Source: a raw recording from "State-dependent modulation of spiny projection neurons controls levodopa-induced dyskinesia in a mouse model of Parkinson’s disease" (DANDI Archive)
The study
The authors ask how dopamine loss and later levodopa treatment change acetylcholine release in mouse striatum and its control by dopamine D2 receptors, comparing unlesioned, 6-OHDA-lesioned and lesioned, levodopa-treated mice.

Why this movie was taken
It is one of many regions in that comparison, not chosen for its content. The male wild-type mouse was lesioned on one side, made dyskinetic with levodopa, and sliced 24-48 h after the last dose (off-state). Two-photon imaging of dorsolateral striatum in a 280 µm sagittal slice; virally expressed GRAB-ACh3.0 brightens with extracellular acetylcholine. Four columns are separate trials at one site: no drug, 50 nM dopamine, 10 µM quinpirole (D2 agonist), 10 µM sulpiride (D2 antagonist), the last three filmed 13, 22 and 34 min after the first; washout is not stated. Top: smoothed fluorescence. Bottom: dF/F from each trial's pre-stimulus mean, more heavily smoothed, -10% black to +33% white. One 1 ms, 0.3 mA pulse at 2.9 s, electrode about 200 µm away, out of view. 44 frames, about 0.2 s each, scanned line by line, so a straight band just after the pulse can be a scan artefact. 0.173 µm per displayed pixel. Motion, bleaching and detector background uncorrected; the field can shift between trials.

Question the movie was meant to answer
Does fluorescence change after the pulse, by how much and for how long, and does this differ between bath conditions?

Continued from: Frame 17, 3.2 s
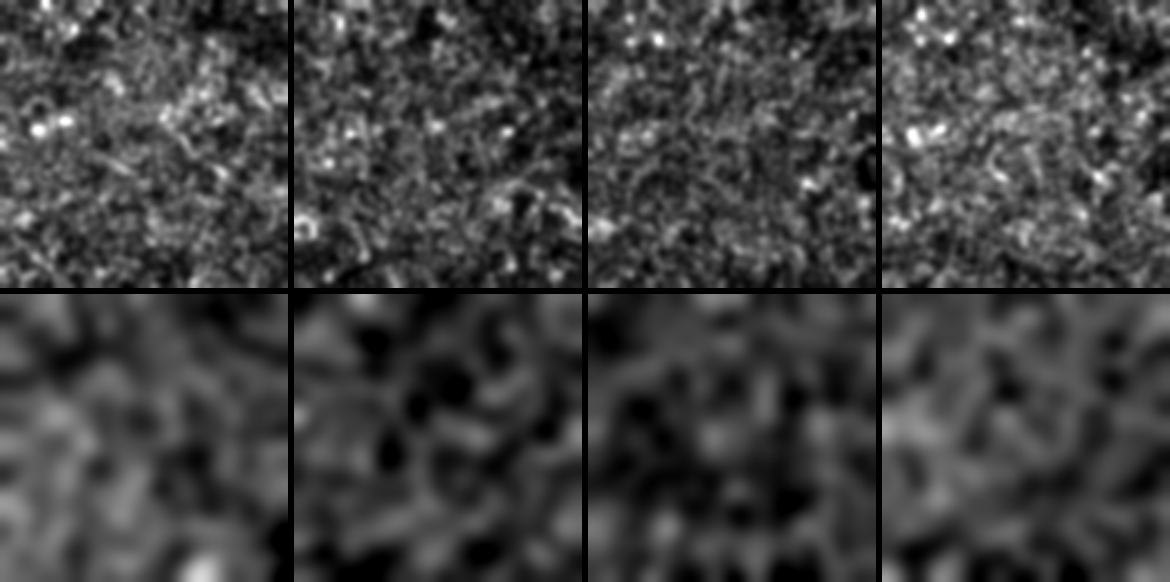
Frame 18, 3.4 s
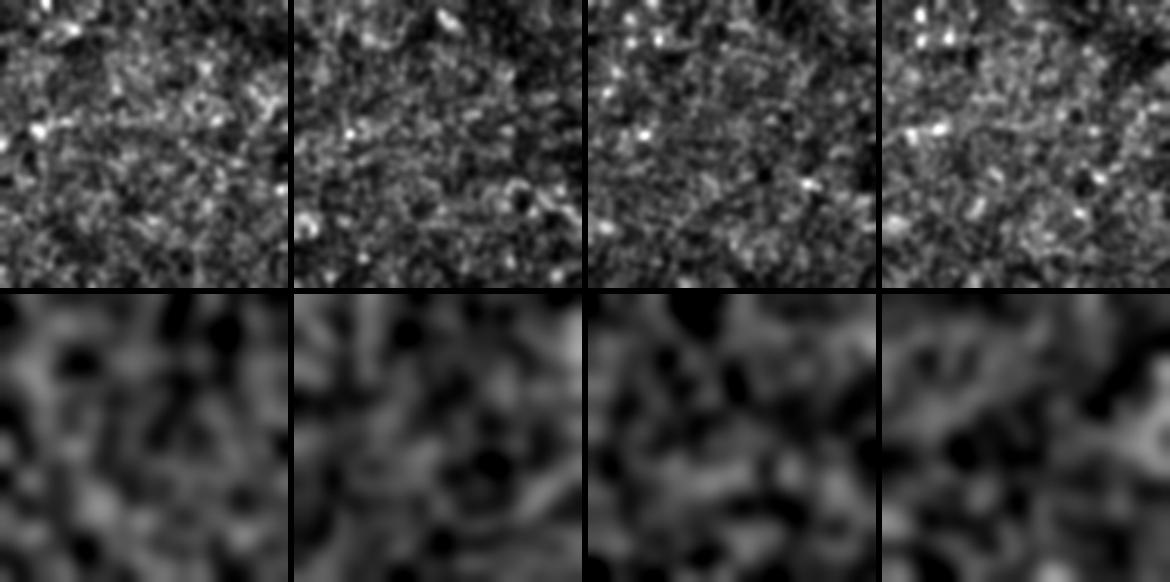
The evoked acetylcholine response is nearly over within about half a second of the pulse. Without drug, the field mean is still about 2% above its pre-pulse level, spread thinly rather than graded in scan order. Sulpiride and dopamine are within 1% of baseline and quinpirole shows no rise.

The no-drug residue may be the slow end of the response, with acetylcholine still leaving the sensor or lingering outside the axons, but a shift of this size is close to the movie's normal fluctuation. The smooth fall over three successive scans supports one volley of release followed by rapid clearance. The order of the trials, no drug above sulpiride, dopamine much weaker and quinpirole flat, fits D2 inhibition of release, though single trials in a fixed drug order cannot measure that effect securely.

The new sulpiride dF/F patch lies beside a sensor-poor gap where low baseline exaggerates small changes, and in lines scanned late. Delayed release is possible but unproven. One of the paired no-drug puncta has dimmed, so my reading of both as mostly fixed structure holds better for its partner.

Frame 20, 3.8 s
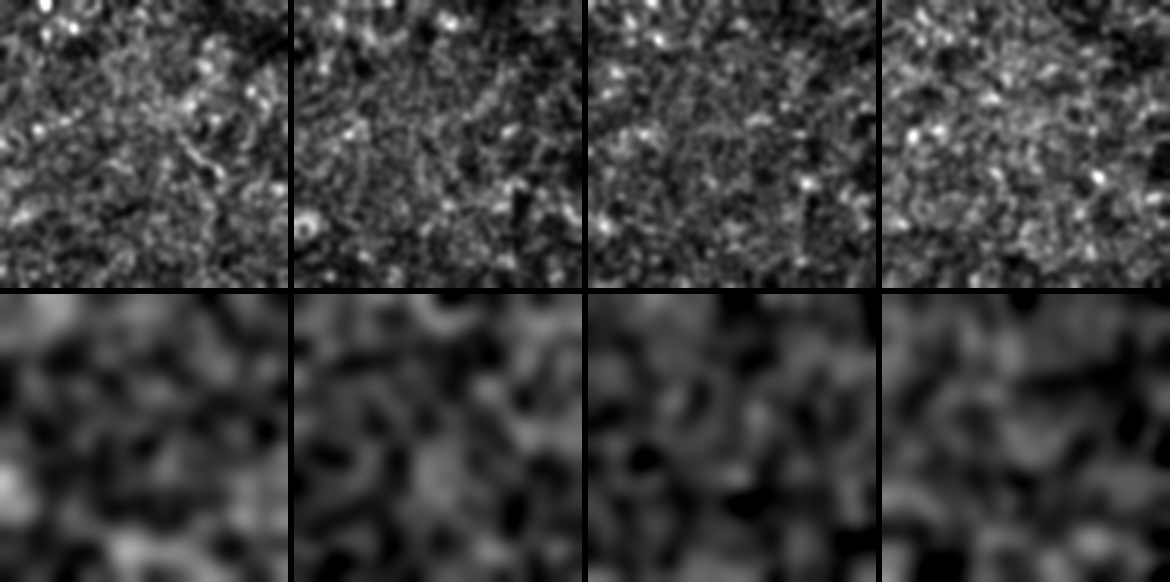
The evoked acetylcholine response has not returned in any trial, with no sign of sustained or rebound firing by the cholinergic network. Without drug, however, the field mean has stayed about 2% above its pre-pulse level for three frames running, from 3.4 to 3.8 s, which probably marks a weak tail of the response. Sulpiride stays 1-2% up, dopamine is at most 1% up and quinpirole shows no rise. The sulpiride patch left open at 3.4 s had largely faded by 3.6 s, giving delayed release under D2 blockade no support, although a very brief event cannot be excluded.

Without drug, several dF/F patches brighten along the margins by 3.8 s. They may contain part of that tail, but each is new in this frame and local noise remains as likely. A thin, kinked sensor-bearing neurite also looks sharper, within the variation expected of a structure near the detection limit.

In the dopamine trial, the kinked process becomes harder to follow while the small ring stays, again fitting noise rather than transmitter signalling.

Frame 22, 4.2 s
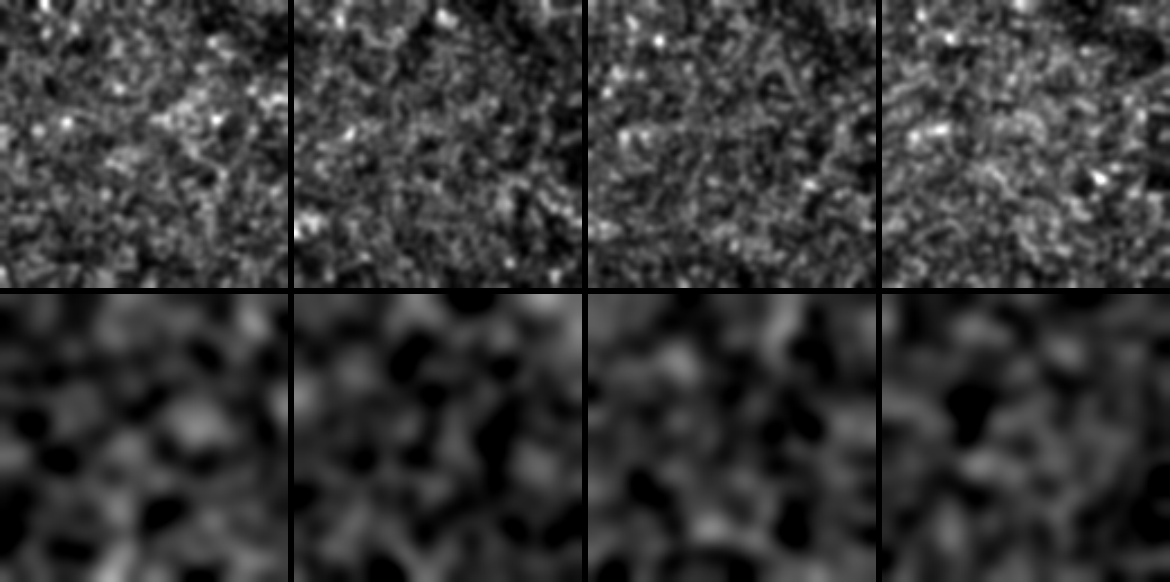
The cholinergic network is back at baseline about 1.3 s after the pulse, with no second wave of release in any trial. The roughly 2% no-drug residue that lasted to 3.8 s had gone by 4.0 s, along with the margin patches, so it gives no evidence of sustained spontaneous release. The kinked neurite faded in that same step, and a dark dF/F patch appeared roughly where it had been. This was that neurite's weakest frame so far, and a brief local loss of signal from sensor-bearing membrane, or photon noise, explains it better than a dip in acetylcholine.

Without drug, a new dF/F patch now overlies bright puncta beside the small dim gap. One frame cannot separate brief local release from the flicker seen there before.

Compared with 3.8 s, the field mean is about 2% lower in the no-drug, dopamine and sulpiride trials but barely changed under quinpirole, the one trial without a response. That pattern is what the end of an evoked tail would produce, although the changes are close to noise. A pause in interneuron firing could also lower acetylcholine tone, but no trial falls clearly below its pre-pulse level.

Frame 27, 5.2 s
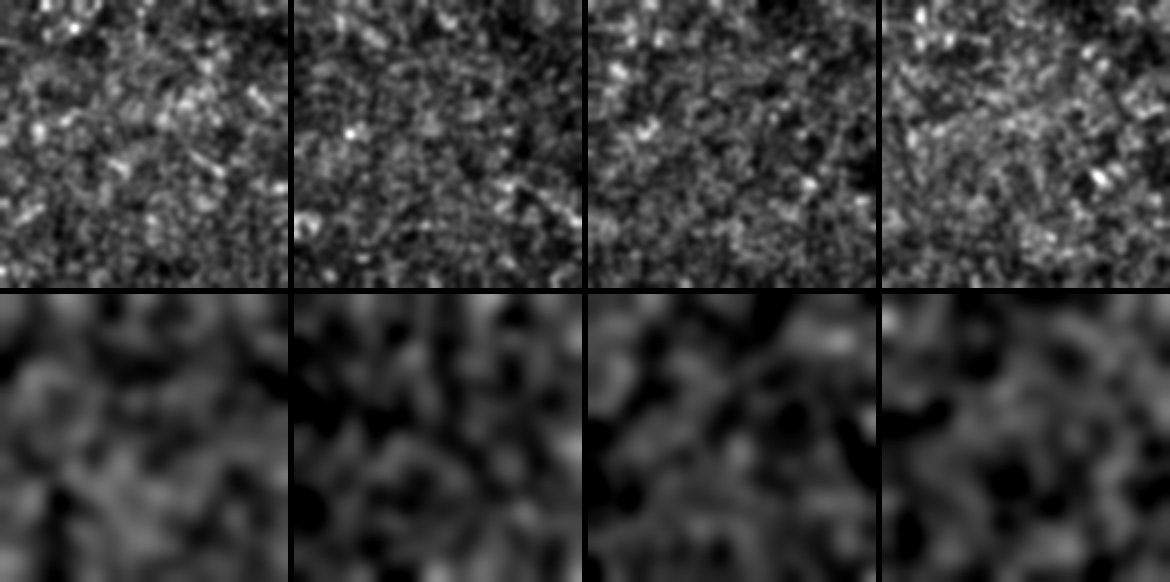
The cholinergic network stays near baseline through 2.3 s after the pulse, with no repeat of the field-wide rise in any trial. The no-drug patch left open at 4.2 s was gone by 4.4 s. A brighter one at a field corner at 4.6 s, and a sulpiride patch over long-standing puncta at 5.0 s, each faded within a frame. Brief spontaneous release could do this, but so could noise.

Without drug, the dimmer neuropil along one margin looks weakly raised in several frames and broadly so now, by a few percent at most, with the whole field about 1.5% above its pre-pulse level. Low ongoing acetylcholine release is possible, though noise over a low baseline is as likely. The no-drug field has not darkened further since 4.2 s, so bleaching is not a strong influence here.

The kinked neurite in the dopamine trial persists, while a thin process under quinpirole emerged at 4.8 s and is now barely traceable, as expected near the detection limit.

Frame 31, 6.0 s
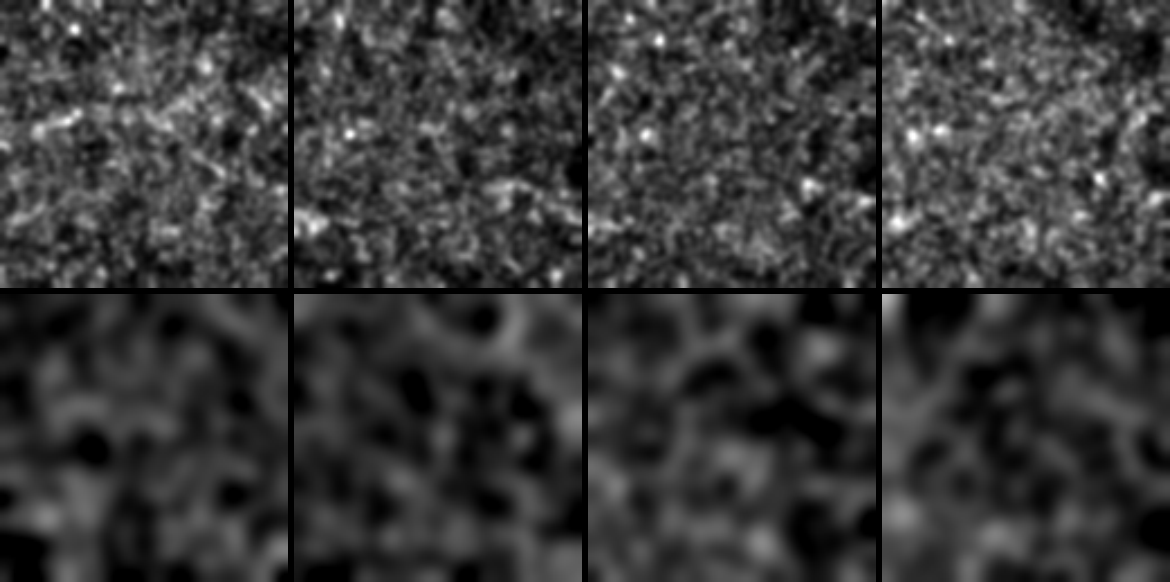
The cholinergic network remains near baseline about 3 s after the pulse, with no second release wave in any trial. The weak no-drug margin elevation fluctuates: it persists partly at 5.4 s, weakens at 5.6 s, returns at 5.8 s and breaks up by 6.0 s, with a dark dF/F patch at one corner. Steady acetylcholine release there now looks less likely, although intermittent release cannot be excluded.

Under quinpirole, a broad dF/F patch appears at 5.8 s and is gone by 6.0 s. A similarly weak rise where D2 receptors are being activated suggests that noise or drift alone can produce such patches. The new sulpiride edge band includes a punctum that also brightens in raw fluorescence, but one frame cannot establish release.

Without drug, the neurite linking several puncta is traceable again, while the dopamine trial's kinked process blurs at 5.6 s and partly returns. Both fit fixed membrane near the focal or detection limit.

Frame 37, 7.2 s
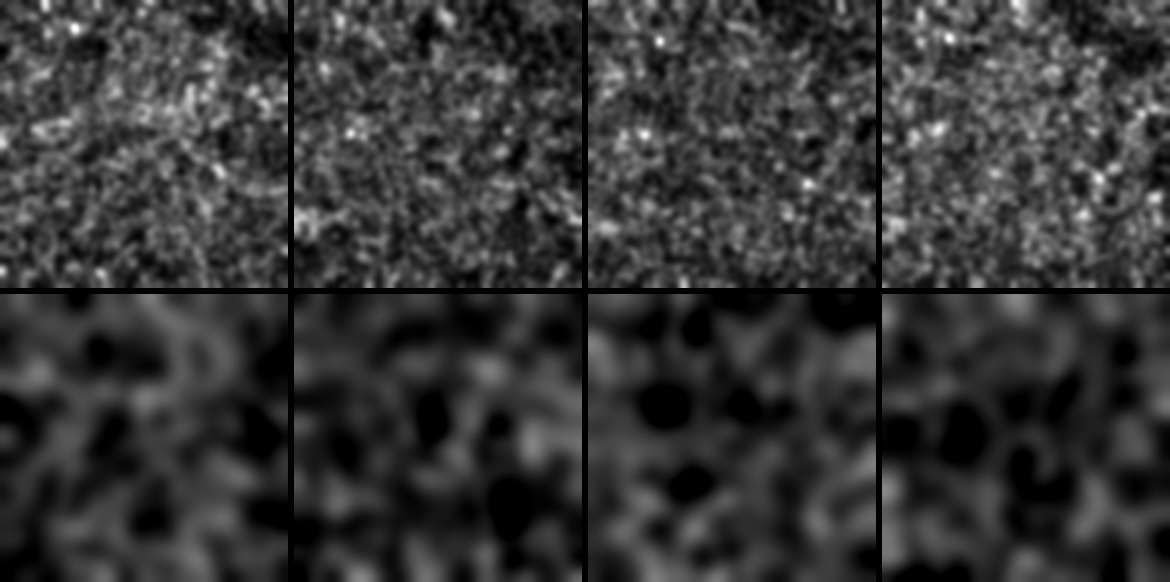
The cholinergic network stays near baseline through 4.3 s after the pulse, with no second field-wide rise in any trial. The sulpiride edge band left open at 6.0 s had largely gone by 6.2 s, so it gives no support for lasting release under D2 blockade.

Under quinpirole, a dF/F patch near a long-standing punctum at 6.2 s is followed at 6.4 s by another a few micrometres away, then lost by 6.6 s. Spreading acetylcholine could do this, but two neighbouring noise patches are as likely, and D2 activation should not favour release. The rounded dark dF/F spots there at 7.2 s were absent one frame earlier, so they do not establish a fall in acetylcholine tone.

In the dopamine trial, the ring and kinked process recur but are fainter by 7.2 s. Their repeated fading without a tissue-wide change again fits fixed membrane near the focal or detection limit.

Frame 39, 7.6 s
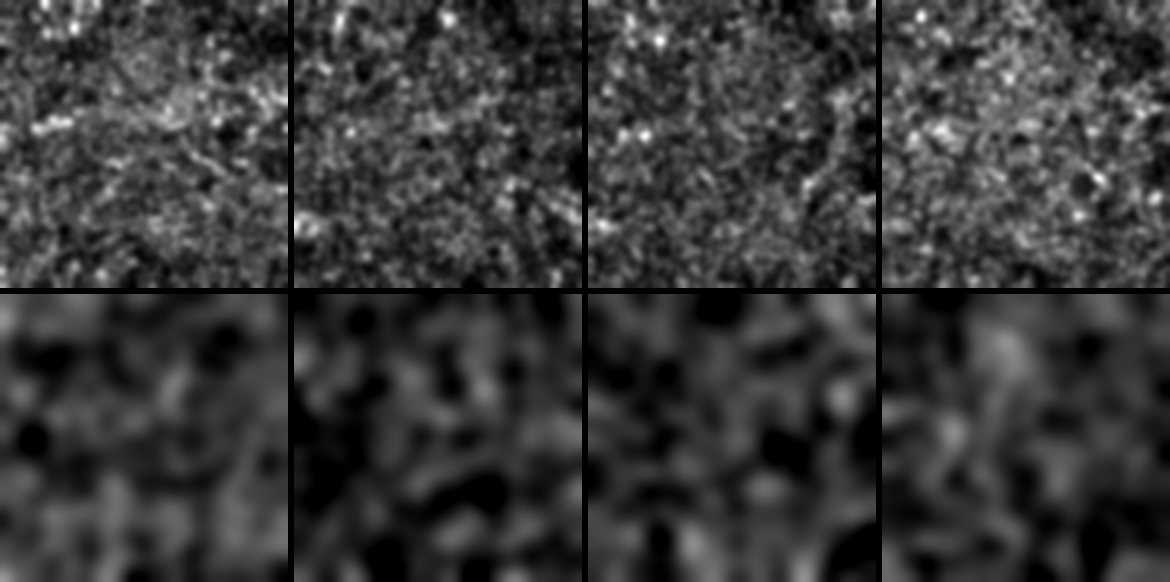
The cholinergic network remains near baseline about 4.7 s after the pulse, with no field-wide release in any trial. The dark quinpirole dF/F spots from 7.2 s had gone or rearranged by 7.4 s, so they do not mark a lasting fall in acetylcholine tone.

Under sulpiride, a weak dF/F patch at 7.4 s is followed at 7.6 s by a broader one overlapping or just beside it. Low-level release under D2 blockade could produce this, but the patch shifts by a few micrometres and stays near earlier flicker, so it is only a candidate.

Under quinpirole, a curved sensor-bearing neurite that was barely traceable at 7.2 s now stands out, with a small dF/F spot over its upper part. The other fixed structures in this trial keep a steady contrast, so photon noise on a barely detectable neurite is likelier than a focus change; release onto it is possible but unproven. Without drug, the neurite linking several puncta and the thin process beside the dim gap also look sharper, again without a tissue-wide rise.

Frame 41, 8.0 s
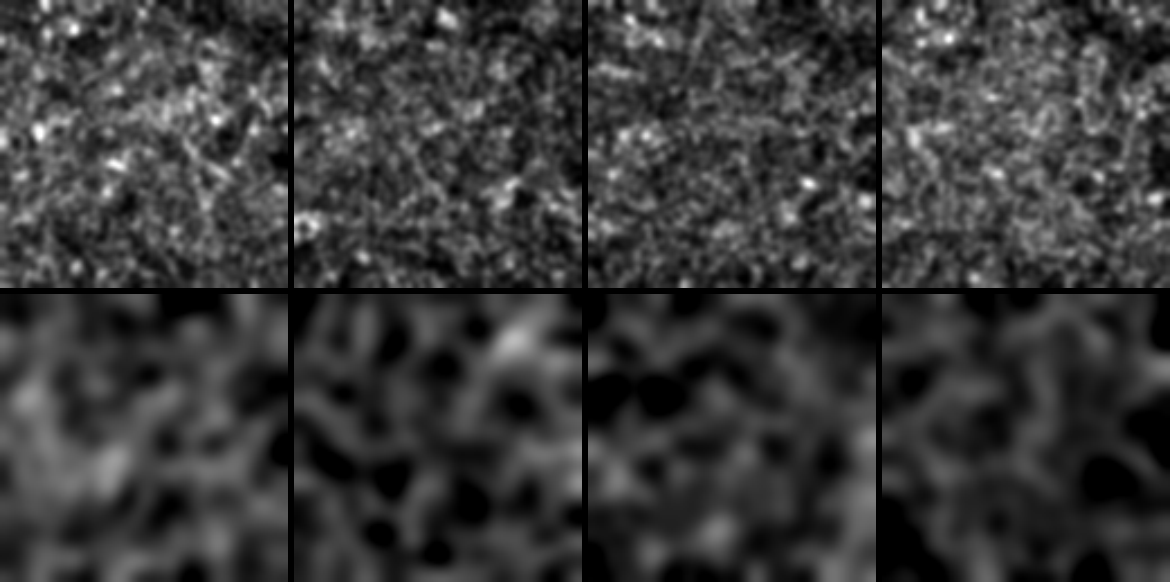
The cholinergic network stays near baseline about 5.1 s after the pulse, and neither candidate from 7.6 s held up. The sulpiride patch was gone by 7.8 s, so D2 blockade still shows no sustained release. The curved quinpirole neurite faded along with its dF/F spot, as expected of noise on a structure near the detection limit.

Without drug, dF/F is now weakly raised over several micrometres of neuropil, with its brightest part near a punctum that also brightened in the raw fluorescence, and the field mean is about 2.5% up, the highest since the first post-pulse second. The patch lies within the band that responded most to the pulse, so spontaneous release is possible, but the rise is new in this frame and a single excursion of this size can arise by chance among so many frames. In the dopamine trial, a similar or brighter patch follows a weak, broad elevation in the same region at 7.8 s. Dopamine clearly weakened the evoked response here, but in slices from lesioned, levodopa-treated mice it can also speed interneuron firing (PMC7380940), so it does not by itself rule out release. This region borders the sensor-poor corner, where a low baseline exaggerates noise, which remains the favoured reading.

The dopamine trial's membrane ring is clear again after fading at 7.2 s, supporting fixed anatomy.

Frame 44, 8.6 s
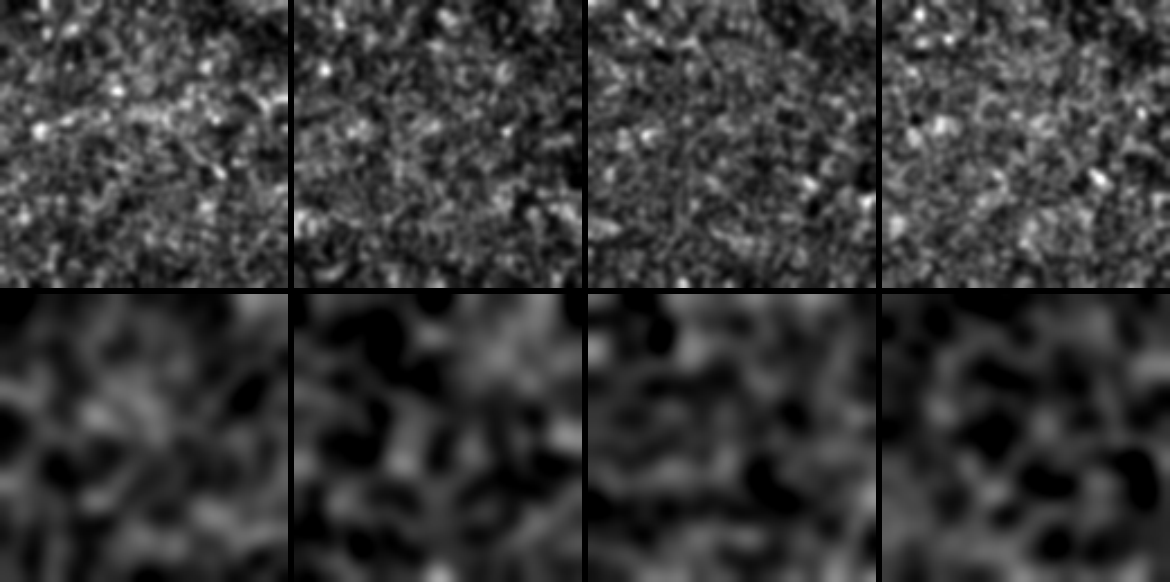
The cholinergic network stays near baseline about 5.7 s after the pulse, when the movie ends, with no second field-wide release in any trial. The no-drug rise at 8.0 s had shrunk and shifted by 8.2 s and was lost by 8.4 s. A separate dF/F spot then appeared nearer the centre and is now broader. Intermittent release could do this, but the patch partly overlies the neurite linking several puncta, a bright structure on which photon noise is largest. The dopamine patch by the sensor-poor corner largely vanished at 8.2 s and now returns as a broad, weak rise, as expected of noise over a low baseline.

Overall, the one clear biological event is the brief post-pulse release: about 18% in the field mean without drug, 10% under sulpiride, 4% under dopamine and none detected under quinpirole. This graded loss is consistent with working D2 receptors on cholinergic interneurons and their axons. The smooth decay over successive scans makes a stimulus artefact unlikely, but single trials and a fixed drug order keep the comparison suggestive.

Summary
Cholinergic interneurons fill the dorsolateral striatum with axons whose acetylcholine is cleared by acetylcholinesterase and diffusion. Dopamine acting on their D2 receptors is known to limit this release. From 0 to 1.2 s all four trials dimmed by about 7-10%, probably bleaching, and up to 2.8 s only noise-like flicker remained, so spontaneous release was neither shown nor excluded. At 3.0 s, just after the pulse, mean GRAB-ACh3.0 fluorescence rose about 18% without drug, 10% under sulpiride and 4% under dopamine, with no detectable rise under quinpirole. The gradient across the field is mostly scan timing: lines read first were nearer baseline, the next carried the peak and later lines had decayed. By 3.2 s about 5% (no drug) and 3% (sulpiride) remained, and a weak tail of about 2% probably lasted to 3.8 s without drug. This fits one volley of release followed by rapid clearance. No second field-wide release appeared through 8.6 s. Persistent puncta and neurites mostly reflected where sensor-bearing membrane sits.

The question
Largely yes for this slice. Fluorescence rose after the pulse in three of four trials, peaking within about 40 ms of the start of the scan at roughly 33% without drug and 19% under sulpiride (averages over the brightest scan lines), and decaying with a time constant near 0.12 s. Dopamine at 50 nM left about a quarter of the no-drug response and quinpirole none above flicker. This is consistent with D2 receptors still restraining release after lesion and levodopa. Sulpiride did not exceed the no-drug response, so it gave no sign of residual D2 tone; in one unlesioned slice from the same study, sulpiride raised a weak response from about 3% to 11%. Single trials, fixed drug order, unstated washout and bleaching prevent a secure estimate of drug effect, and one slice per condition cannot show what lesion or levodopa changed.

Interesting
First, the signal decayed about ten times faster than the 0.9-3.7 s reported for this sensor after electrical stimulation of slices (PMC9363114). Similar rapid decay in other mice of this study, and its absence under quinpirole, make a stimulus artefact unlikely. Confidence in the fast decay is high, in its cause low. Line scans, an acetylcholinesterase inhibitor, tetrodotoxin and a non-binding sensor would separate release, clearance and sensor unbinding.

Second, at right angles to the scan-timing gradient, a band across the middle of the field rose most without drug (about 27%, against 12-15% at the edges) and, less clearly, under sulpiride. Cholinergic axons may be denser or better recruited there. Confidence is moderate for the pattern, low for the cause. Repeating trials with rotated scanning and moved electrodes, then staining for the acetylcholine transporter VAChT, would test this.

Third, a labelled neurite linking several puncta recurred without drug, including at 1.0 and 8.6 s. It could be a varicose axon, perhaps cholinergic, or a dendrite crossing bright membrane. Confidence in a fixed neurite is moderate, in its identity low. Imaging a z-stack with labelled cholinergic neurons would identify it; repeated pulses would test for local release.

